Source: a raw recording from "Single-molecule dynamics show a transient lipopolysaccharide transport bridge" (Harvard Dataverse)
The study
The authors image single dye-labelled subunits of the machine (LptA, B, C, D or E) by TIRF, which lights only the side of each cell next to the coverslip. These proteins carry LPS from the inner to the outer membrane. The bacteria are inferred, not stated, to be live Escherichia coli.

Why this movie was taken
It is one of many recordings made to measure spot lifetimes; other sets track movement at 0.1 s per frame or alter LptC or LpxC. Here the cells are untreated and no stimulus is recorded. Grey is labelled LptB, the cytoplasmic ATPase of the inner-membrane complex (tag and dye unknown). Cell outlines are not shown. 150 frames, 0.50 s apart (exposure unknown), 0 to 74.8 s, from the start of a 200 s recording. The crop is 30.7 µm wide, 0.080 µm per pixel after 2x enlargement, lightly smoothed, with a static background subtracted and fixed contrast; no bleach or drift correction. Spots are diffraction-limited and can also vanish by bleaching, blinking or leaving the lit zone; some may be dye stuck to the glass.

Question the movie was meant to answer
How long do individual LptB spots remain visible, and do they stay in place or move?

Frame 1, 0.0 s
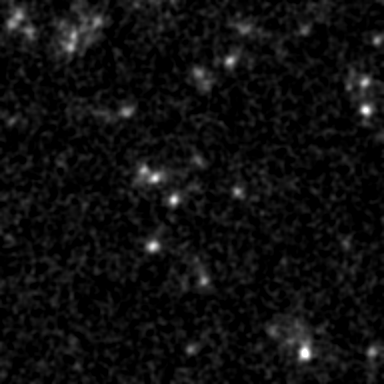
LptB is the motor of the LPS export line. In work on E. coli and its relatives, two LptB subunits sit on the cytoplasmic face of the inner membrane beneath LptF and LptG. Their ATP binding and hydrolysis drive LPS out of the membrane onto LptC, then along a periplasmic bridge of LptA to LptD/E, which inserts it into the outer surface (PMC5548808). A motor coupled to a bridge should be held nearly still, because outer-membrane proteins have restricted mobility and a link to them slows an inner-membrane partner to match, as a colicin bridge does to TolA (PMC5852019). An unbridged inner-membrane complex should wander further, although stillness is not proof of a bridge: TonB stays within about 0.27 µm of its place for seconds without ligand (PMC5147803). LptB free in the cytoplasm would move too fast to form a sharp spot. Spot lifetime and motion therefore probe how long the machine stays assembled, with bleaching setting an upper limit on what can be measured.

At the start, labelled LptB is sparse: roughly twenty compact spots, some isolated and some grouped within patches a few micrometres across, about the size of a rod-shaped cell. The compact spots probably mark membrane-bound LptB that moved little during the exposure. The haze around some, as at lower right, could be mobile or out-of-focus LptB, or cell autofluorescence. Brightness differences might reflect one versus two dyes per dimer, or depth in the lit zone. One frame cannot separate bridged complexes from slow free ones or dye on glass.

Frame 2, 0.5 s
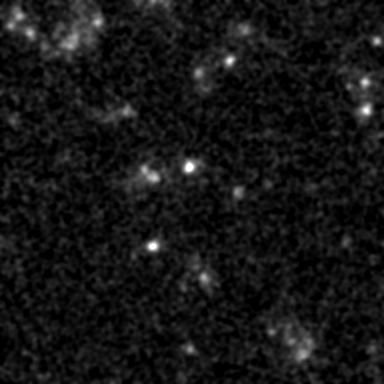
Most labelled LptB stays put over this half second. The isolated molecules at upper right, centre right and left of centre, and the close pair near the middle, keep their positions to within roughly 0.1 µm. That is slow even for a membrane protein and fits an inner-membrane motor held by a bridge, though one interval cannot exclude slow unbridged complexes or dye on glass.

A few signals behave differently. The bright LptB spot below the central pair is gone, and a brighter one appears almost 3 µm away. One molecule making that trip would need to diffuse at several µm²/s, far too fast for a membrane complex, so these are probably two separate events: bleaching, blinking or loss at one site, and arrival or recovery from a dark state at the other. The brightest lower-right spot also drops sharply, leaving a dimmer spot within haze, as if one dye of several had switched off or LptB had become mobile.

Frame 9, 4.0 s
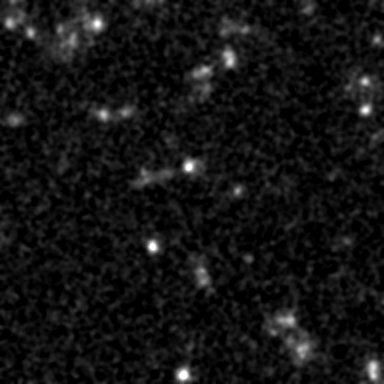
LptB now separates into two behaviours: some molecules hold one position for the full 3.5 s, while others shift between frames within a cell-sized region. The bright central molecule, the one below it and the pair at the right edge stay within about 0.1 µm. This strengthens the case for anchoring, as expected if a bridge holds the motor, though the bright molecule standing alone, with no surrounding haze, could be dye on glass.

The close pair beside the central molecule, which I had counted as stationary, dissolves into a changing, elongated haze about 3 µm long. A compact spot appears there at 3.0 s and is gone half a second later, perhaps LptB pausing at the membrane or a blink. That haze is probably unbridged or cytoplasmic LptB sampling its cell, with some autofluorescence possible.

New bright spots also appear at the lower edge, the brightest only from 3.5 s. They could be LptB newly captured, entering the lit zone or leaving a dark state.

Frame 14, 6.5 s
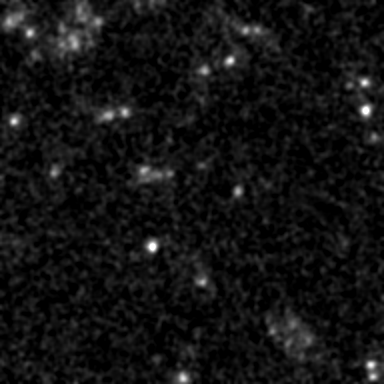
LptB seems to move between mobile and held states. In the short patch left of centre, the elongated haze yields a compact spot at one end by 5.0 s, which keeps its position to within about 0.1 µm through 6.5 s. That outlasts the earlier half-second flash and suggests mobile LptB being captured into a slower complex, perhaps docking with LptF/G or joining a bridge, though a dye recovering from its dark state would look similar. In the pair above it, one LptB stays fixed while its neighbour fades, shifts and re-forms within the same cell-sized strip.

The bright central LptB ends abruptly between 4.0 and 4.5 s and does not recover its brightness. Such a single step fits bleaching of one dye or release into fast diffusion; only a faint signal remains nearby, so its loss cannot be read as bridge disassembly. The lower-right patch loses its compact spots, leaving mostly haze.

The isolated molecule below centre remains unchanged, so dye on glass is still possible there.

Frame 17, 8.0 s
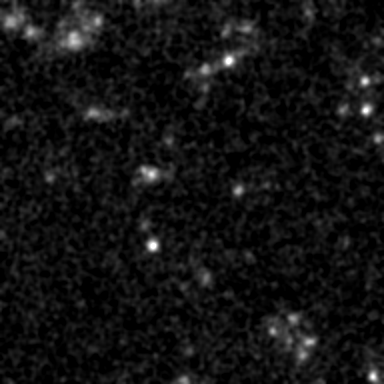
LptB now shows several held sites inside one cell-sized patch at lower right. The haze resolves by 7.0 s into about five spots, and four return at the same places at 8.0 s, within about 0.1 to 0.2 µm. My earlier "mostly haze" was therefore incomplete: this patch probably contains several slow membrane complexes among mobile LptB, with blinking hiding some at times. In the short patch left of centre, the probable capture at one end persists, and a second LptB signal gathers about 0.7 µm away from 7.0 s as the far end fades.

Elsewhere LptB sites dim without clearly ending. The left-edge molecule falls in one step to about a third of its brightness at 7.0 s but stays faintly visible in place, as if one of several dyes had switched off or bleached. In the pair above the short patch, the formerly fixed LptB fades while its neighbour's signal shifts away; a blink, bleaching or release could explain that. Persistent molecules also blur from 7.0 to 7.5 s and sharpen by 8.0 s, probably a focus wobble, so their brief dimming does not report dissociation.

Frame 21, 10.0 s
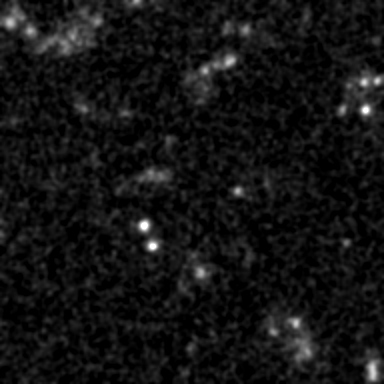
LptB in the short patch left of centre goes back to sampling its cell. The two close spots at 8.0 s weaken, signals stand at opposite ends of the patch about 2 µm apart by 9.0 s, and by 10.0 s only dim haze remains. The probable capture seen from 5.0 s therefore lasted only a few seconds, as expected for a transient complex that releases LptB, though bleaching of the held dye fits too. In the cell-sized strip above, one LptB creeps from the middle toward one end, ending about 0.7 µm further along by 10.0 s. That slow, traceable motion looks like a membrane complex without a bridge rather than free cytoplasmic LptB. At the strip's other end, the fixed LptB that had faded is back at its old place by 9.5 s, so its loss was probably a blink.

New held sites appear meanwhile. About 1.8 µm from the isolated molecule below centre, a faint signal at 8.0 s becomes a bright spot by 8.5 s and stays fixed to 10.0 s. LptB may have been captured there, but recovery from a dark state is equally possible, and because neither spot has haze around it, dye on glass remains a real alternative. At the right edge, another LptB appears at 8.5 s beside a persistent one and also holds its place.

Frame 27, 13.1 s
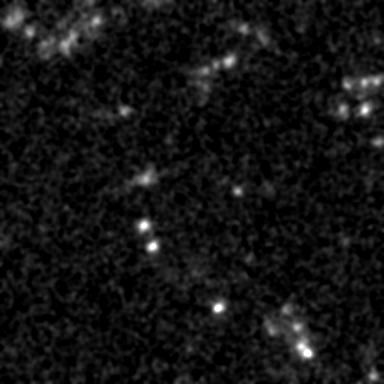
LptB keeps cycling between held and mobile states, most clearly in the lower-right patch. There one site brightens from 10.5 s, peaks as an elongated signal at 12.0 s, then dims and resolves by 13.1 s into two spots roughly 0.8 µm apart, while two other sites persist nearby. Two closely placed membrane complexes fit better than one jumping molecule, though a slow-moving LptB could contribute.

In the cell-sized patch right of the bright pair, LptB loses its compact spot by 11.0 s, re-forms one faintly at 12.6 s and is only haze at 13.1 s, as expected for brief pauses at the membrane. About 3 µm away, a bright LptB signal appears in one step at 12.6 s and stays put. With no haze before or around it, it could be dye landing on glass as easily as capture or recovery from a dark state.

The bright pair still holds, the newer member now for 4.5 s, so some sites clearly outlast the brief captures.

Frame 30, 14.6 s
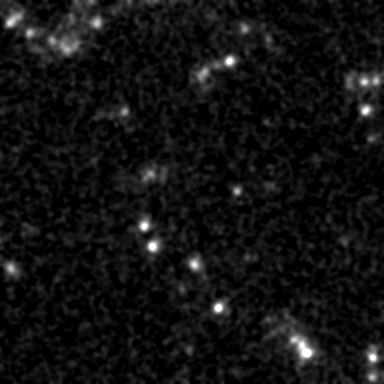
LptB in the cell-sized patch right of the bright pair is held again. Its haze at 13.1 s gathers into a faint, elongated spot by 14.1 s and a compact, bright one at 14.6 s. Repeated pauses within one patch suit mobile LptB recurrently docking at the membrane better than dye landing on glass, although recovery from a dark state remains possible. This hold is only about half a second old, so bridging is unproven.

Other LptB sites appear at the left edge and in the lower-right corner from 13.6 s and stay put. At the right edge, one LptB vanishes by 13.6 s while its neighbour 1.8 µm away persists, probably bleaching or release rather than a focus change. In the lower-right patch, the brightest site holds, but upper sites fade by 14.6 s as a signal appears about 1 µm away. If that is one LptB moving, it is unlikely to be bridged.

The bright pair persists, its newer member now for about 6 s.

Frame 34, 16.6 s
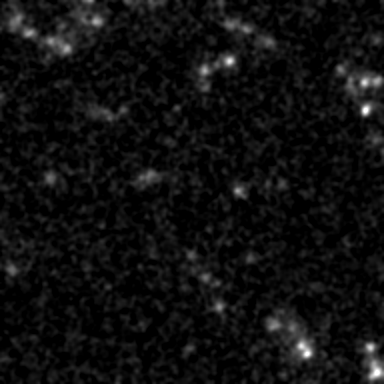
Both members of the bright LptB pair end together: each is compact and fixed through 16.1 s, then absent at 16.6 s. The older had held for the whole recording so far and the newer for about 7.5 s. Two independent bleaching or release events in the same half second would be a coincidence; a shared cell lifting from the glass is another guess, as neighbouring spots stay visible, so focus loss is unlikely.

In the patch to their right, LptB's hold is brief. Its spot dims by 15.1 s and is lost by 15.6 s, leaving faint, changing signals that suit release into the mobile pool. The nearby LptB that appeared at 12.6 s drops sharply by 15.1 s, but a dim signal remains at its site, perhaps from a second labelled LptB.

In the lower-right patch, the LptB opposite the close pair disappears at 14.6 s and is back from 15.1 s, about 0.45 µm from its former place. A short slide of a slow complex or a second molecule fits this better than a wholly new site. In the corner, LptB signals merge and re-separate at shifted positions, so my "stay put" no longer holds there; those complexes are probably unbridged.

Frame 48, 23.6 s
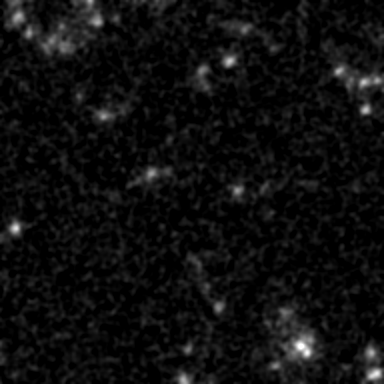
LptB keeps a long-held population alongside one that docks only briefly. The close pair in the lower-right patch, about 0.8 µm apart, holds its place for all 7 s, as do several right-edge sites, including the bright isolated one, which steps down in brightness at 23.6 s as if one of its dyes had bleached. Another LptB appears in one step at about 20 s at the end of the right-edge row and stays there. Such persistence suits motors anchored by a bridge, although slow unbridged complexes remain possible.

The dim LptB left at the site that lit up at 12.6 s also stays fixed. It lies about 1 µm beyond the end of a thin haze below centre, which is the same cell where LptB had been pausing to the right of the former bright pair. No haze reached this place before the spot appeared in one step, so it may lie outside that cell, and dye on glass remains a real alternative.

Left of centre, LptB in the upper strip gathers into a spot at 17.6 s, spreads along the strip by 20.1 s, then gathers near the same place by 22.6 s. Repeated docking fits, though blinking or a different LptB could contribute.

At the left edge, one LptB is lost by 19.1 s, and a brighter one appears over 3 µm away by 22.6 s and stays put. These are probably separate events; with little haze around it, the newcomer could be dye on glass.

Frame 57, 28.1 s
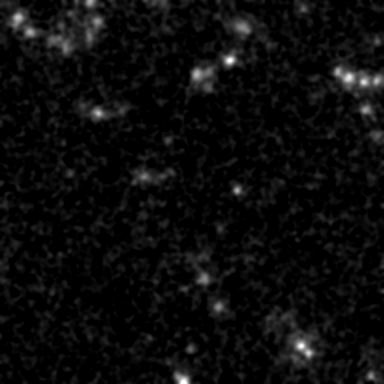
LptB is captured within haze in one cell and keeps pausing in another. In the right-edge row, a hazy signal between persistent sites sharpens in one step to a compact LptB spot at 24.6 s and stays for 3.5 s. Because it condenses out of a cell's haze, capture into a longer-lived complex fits better there than dye on glass, though recovery from a dark state is possible. In the thin cell below centre, a signal gathers at 25.1 s, spreads at 26.1 s, then sharpens from 26.6 s and dims by 28.1 s. Mobile LptB probably docks, releases and docks again, although blinking fits too. The LptB about 2.6 µm away, beyond the visible end of that cell, stays fixed throughout.

The close pair in the lower-right patch still holds, while a third LptB flashes beside it at 24.1 s and is gone by 25.1 s, too brief to suggest bridging.

The left-edge newcomer fades in place and is lost by 27.1 s. Its gradual dimming suggests several dyes bleaching or LptB leaving the lit zone more than one release. Left of centre, the upper strip's LptB spreads, then regathers about 0.5 µm from its former site by 28.1 s.

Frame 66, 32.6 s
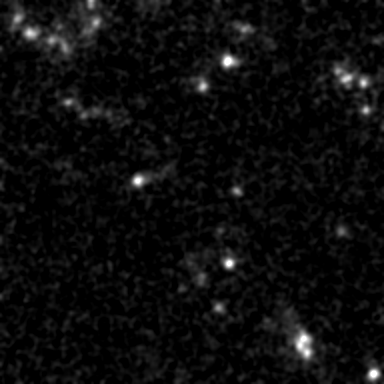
LptB in the short patch left of centre goes from sampling its cell to being held. Its mid-cell signal is gone by 28.6 s, most of the light stands at one end by 29.1 s, and it forms a compact spot by 29.6 s that stays through 32.6 s. The rest of the cell dims by about a third as the spot forms, which supports capture from the cell's own LptB. The spot gains about three times that much light, however, so LptB entering the lit zone or a dye recovering from its dark state probably contributed. With a faint tail of haze still marking the cell, a membrane complex fits better than dye on glass, though 3 s does not prove bridging.

The upper strip does the reverse: its LptB spot spreads into haze by 29.1 s, and a faint signal stands about 2.5 µm away at 32.6 s, suggesting release.

In the upper central cell, two LptB sites shine together at 31.1 s, but only one remains by 32.1 s, so two molecules fit better than one hopping. The lower-right patch gains a third site beside the close pair by 32.1 s.

Below centre, a bright LptB appears by 32.1 s without surrounding haze; capture or dye on glass could explain it.

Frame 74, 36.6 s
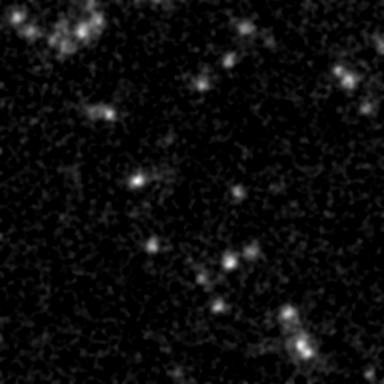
LptB in the short patch left of centre stays captured: its spot keeps one position within about 0.1 µm from 29.6 to 36.6 s, outlasting the earlier holds there. A bridged motor fits, though a slow unbridged complex does too.

Mobile LptB docks again elsewhere. In the thin cell below centre, haze condenses by 36.1 s near the former docking site, about 2.7 µm from the still-fixed LptB beyond that cell's end. In the upper strip, LptB regathers at one end by 36.6 s. The lower-right patch gains a site about 3 µm from the close pair at 33.1 s, and it persists while the pair dims. At the right edge, a row LptB visible since the start is lost by about 35.5 s.

The corner LptB nearly disappears at 33.1 s, returns at the same place by 34.1 s, then drops again by 35.1 s. Blinking or brief movement out of the lit zone probably explains this, so some apparent recaptures could be the same molecule. At 36.6 s a spot also lights up within about 0.1 µm of the older member of the bright pair lost 20 s earlier, which suits a long dark state or a sticky place on the glass more than a new bridge. The bright upper-central LptB drops in place to a dimmer level by 36.1 s, possibly through bleaching of one of several dyes.

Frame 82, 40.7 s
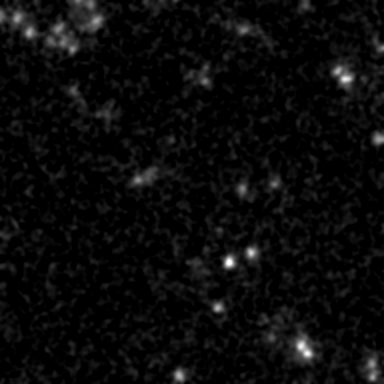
LptB in the short patch left of centre loses its hold after about 8 s: the compact spot at 36.6 s grows a tail at 37.1 s and is gone by 37.6 s. Little of its light reappears along the cell, so bleaching, or departure beyond the lit zone, fits at least as well as release into a visible mobile pool. From 38.7 s a dimmer LptB signal gathers at the same end, within about 0.1 µm, and is still favoured at 40.7 s, which hints that the place can hold LptB again or that a second labelled LptB was there.

Release is clearer in the cell right of centre. There a molecule held since the start leaves its place at 37.6 s, and light then wanders in the same cell, about 0.4 to 0.6 µm away, through 40.7 s. A held LptB becoming mobile explains this better than bleaching, and argues against dye on glass, though a second molecule could contribute. The bright isolated right-edge LptB also ends at 37.1 s and the bright upper-central one by 40.2 s. By now the whole field has lost about half its signal, so bleaching is probably ending many long holds.

In the thin cell, docked LptB lasts through 39.2 s and is only haze by 40.2 s, while the molecule beyond its end stays fixed. In the lower-right patch, the site that appeared at 33.1 s dissolves into haze by 38.2 s as the close pair holds. The spot that had relit at the former bright pair's site lasts only about a second, which suits a blinking dye.

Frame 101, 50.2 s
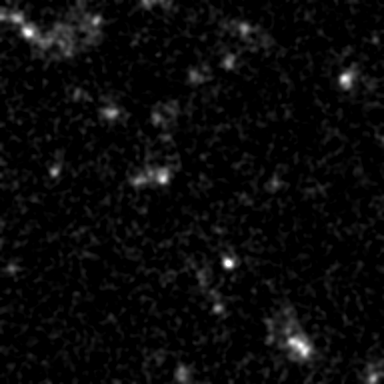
LptB in the upper strip left of centre docks, releases and docks again at nearly the same place: its haze becomes a compact spot by 47.2 s, spreads along the strip at 48.7 s and regathers by 50.2 s. In the short patch below it, LptB is both held and mobile: a dim signal stays at the end used from 29.6 s, within about 0.1 µm, over a changing haze, and a brighter spot forms about 2 µm away toward the opposite end by 50.2 s. Capture there is therefore probably not limited to one preferred site, although the first end is favoured.

Longer-held LptB is thinning out. One member of the bright pair below centre is gone by 42.2 s, and one of the upper-right pair by 45.2 s after about 24 s in place, while each partner stays fixed. Such independent losses suit bleaching or release, not focus. The fixed LptB beyond the end of the thin cell also persists.

The lower-right close pair merges into one bright spot at 45.2 s, then re-separates at shifted positions. My "anchored" reading is weakened: slow unbridged complexes or several blinking molecules fit better.

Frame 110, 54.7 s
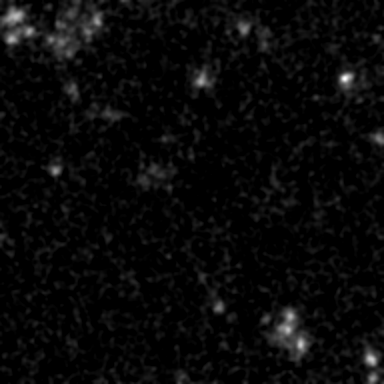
Most LptB docking over these 4.5 s is brief, while a few sites hold. In the short patch left of centre, the bright spot at 50.2 s is already gone by 50.7 s, so that event was a pause of under about a second rather than a stable capture. The dimmer LptB at the cell's other end keeps its place until 52.2 s and then drops in one step to haze level, after about 14 s. Bleaching or release could end it, and only mobile haze remains by 54.7 s. In the upper strip, LptB spreads, regathers at 51.7 s and is only faint haze by 54.2 s.

In the lower-right patch, one LptB dims but keeps its place within about 0.1 µm throughout, as others come and go. A second site, sharp by 54.2 s, is in the same place at 54.7 s, with a third about 1 µm from it. Anchored and mobile complexes sharing the patch fit this, though blinking contributes.

The bright LptB below centre is dim at 51.2 s and gone by 51.7 s without haze, about 19 s after it appeared, while the LptB beyond the thin cell's end persists. Bleaching, perhaps of two dyes, suits that better than release, and dye leaving the glass is also possible. In the lower-right corner, a second site appears by 53.2 s, about 1.5 µm from the first by 54.7 s.

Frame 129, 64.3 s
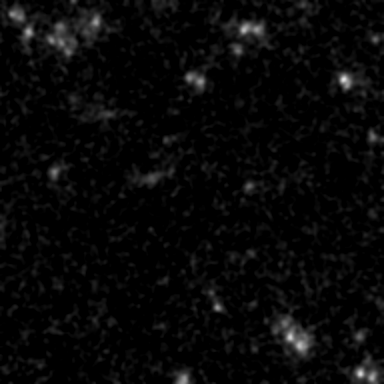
LptB's longest-held sites persist while mobile LptB keeps docking around them. The molecule beyond the thin cell's end stays within about 0.2 µm of its place, as it has since 12.6 s, while faint signal comes and goes along the cell's haze. About 52 s of near-stillness suits a bridged motor, but the spot lies about 1 µm outside the visible haze, so dye on glass would look the same. Better evidence comes from the right-edge row, where the LptB that condensed out of haze at 24.6 s is still held 40 s later. Replacement or blinking could be hidden at either site.

At one end of the lower-right patch, LptB occupies nearly the same site throughout. Its signal surges at 56.2 s and again at 59.2 to 61.2 s, then falls by 62.8 s. Because dimming is followed by recovery, extra LptB probably joins or blinks within one diffraction-limited site; sites elsewhere in the patch rearrange.

In the upper strip, LptB is compact at 57.7 s and spread again by 59.2 s, while the short patch stays mostly mobile. In the upper central cell, haze at 62.8 s gives two spots about 1.1 µm apart at 64.3 s, suggesting fresh docking. The corner sites also rearrange, supporting unbridged complexes there.

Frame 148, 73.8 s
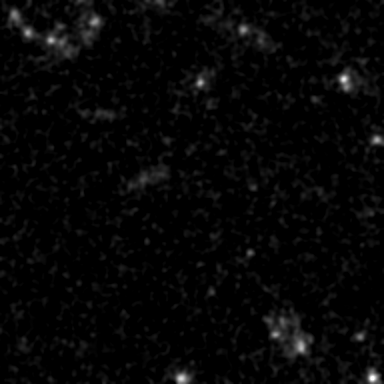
LptB beyond the thin cell's end finally loses its hold: the fixed molecule is still in place at 66.8 s but gone by 67.3 s, leaving only the faint signal along the cell. About 54 s of near-stillness suits a bridged motor, but one loss cannot separate release from bleaching, and its place outside the visible haze leaves dye on glass open.

The lower-right patch shows turnover in a single cell. Compact LptB sites blur into haze by 65.8 s; one site then forms by 67.8 s and holds within about 0.3 µm to 73.8 s, while another returns at the opposite end, close to where LptB sat at 64.3 s. Recapture is plausible there, as is dark-state recovery.

In the corner, one LptB stays fixed from about 67 s as its neighbours shift and vanish, so my "unbridged" label does not fit every complex there. At far left, an LptB held since about 49 s shifts about 0.8 µm by 69.3 s and is faint or lost from 70.8 s, arguing against dye on glass. The short patch stays mobile.

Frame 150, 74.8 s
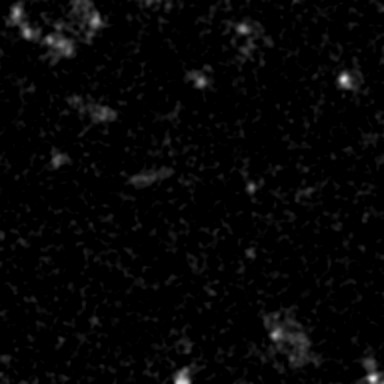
LptB is still split between held and mobile states as the recording segment ends. In the lower-right patch, LptB at one end dims by 74.3 s and is only haze by 74.8 s, while a second site in the same cell, about 2 µm away, keeps its place. That suits release of one complex beside a surviving one, although bleaching over a haze of mobile LptB would look alike.

At the right edge, an LptB spot broadens at 74.3 s and is gone at 74.8 s. Loss through blurring hints at LptB moving off or leaving the lit zone rather than simple one-step bleaching; a focus wobble could add blur, but the bright upper-right LptB still holds, 50 s after it condensed out of haze.

The short patch and upper strip remain mobile haze. Overall, holds here range from under a second to at least 50 s, suggesting both transient and stable complexes. The field has meanwhile lost about 70% of its signal, so bleaching probably cuts the longest holds short, and without a bleaching control these durations are not bridge lifetimes.

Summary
In earlier work on E. coli and related bacteria, LptB hydrolyses ATP beneath LptF/G to push LPS along a bridge toward LptD/E. Bridged LptB should stay nearly still, unbridged complexes should wander, and free cytoplasmic LptB should blur. Here, sparse LptB shows held and mobile behaviour throughout. In the short cell-sized patch left of centre, it changes from haze to a compact spot at 29.6 s, stays put for about 8 s, and is lost by 37.6 s. A dimmer signal then occupies the same place until 52.2 s, and a brief spot shows toward the opposite end at 50.2 s. In the cell right of centre, a molecule held from the start leaves its place at 37.6 s and light then wanders nearby, the clearest sign of release. In the right-edge row, LptB condenses out of haze at 24.6 s and is still there at 74.8 s. In the lower-right patch, sites appear, dim and rearrange, leaving one compact spot in haze at 74.8 s. Probably LptB cycles between a mobile pool and membrane complexes of differing stability, with bleaching and blinking superimposed.

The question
Partly. Visible holds range from under a second (50.2 s, short patch) through about 8 s (29.6 to 37.1 s, same patch) to 37 s (cell right of centre) and at least 50 s (24.6 to 74.8 s, right-edge row). A spot just beyond the thin cell below centre lasts 54 s (12.6 to 66.8 s), but about 1 µm outside the visible haze, so it could be dye on glass. Some upper-left and upper-central sites stay occupied for the whole 74.8 s, although replacement could be hidden. Most long-held spots stay within about 0.1 to 0.3 µm. Others creep, as in the upper strip, where one LptB covers roughly 2 to 3 µm between 6 and 12 s, or spread into haze. The field loses about 70% of its signal in 75 s, with a time constant near 38 s, so bleaching probably limits the long holds. No control here separates it from release, and half-second frames blur fast motion, so these are visibility times, not complex lifetimes.

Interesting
First, LptB seems to return to a favoured place: one end of the short patch is occupied from 29.6 to 37.1 s and again, more dimly, from 38.7 to 52.2 s. This could mean the motor exchanges at one assembly site, or that two labelled LptB shared it and one bleached, since little of the lost light reappears in the cell. I am fairly sure of the reoccupied place, less of its cause. Faster tracking with a second-colour LptF/G or LptC, plus a docking-defective LptB, would test it.

Second, several bright spots with no haze around them appear or vanish in one step, and one relights for a second at 36.6 s where a spot had been lost 20 s before. They could be LptB in dim cells, or dye on glass that would lengthen measured lifetimes. Confidence is low. Cell outlines and unlabelled cells exposed to dye would tell.

Third, patches differ: the lower-right one often holds several sites, while the short patch is mostly haze. Cells may differ in bridge number, or simply in labelling or overlap. I am fairly sure of the difference, not its meaning. Labelling counts, LptC depletion and recordings with dark gaps between exposures could separate bridge number, release and bleaching.

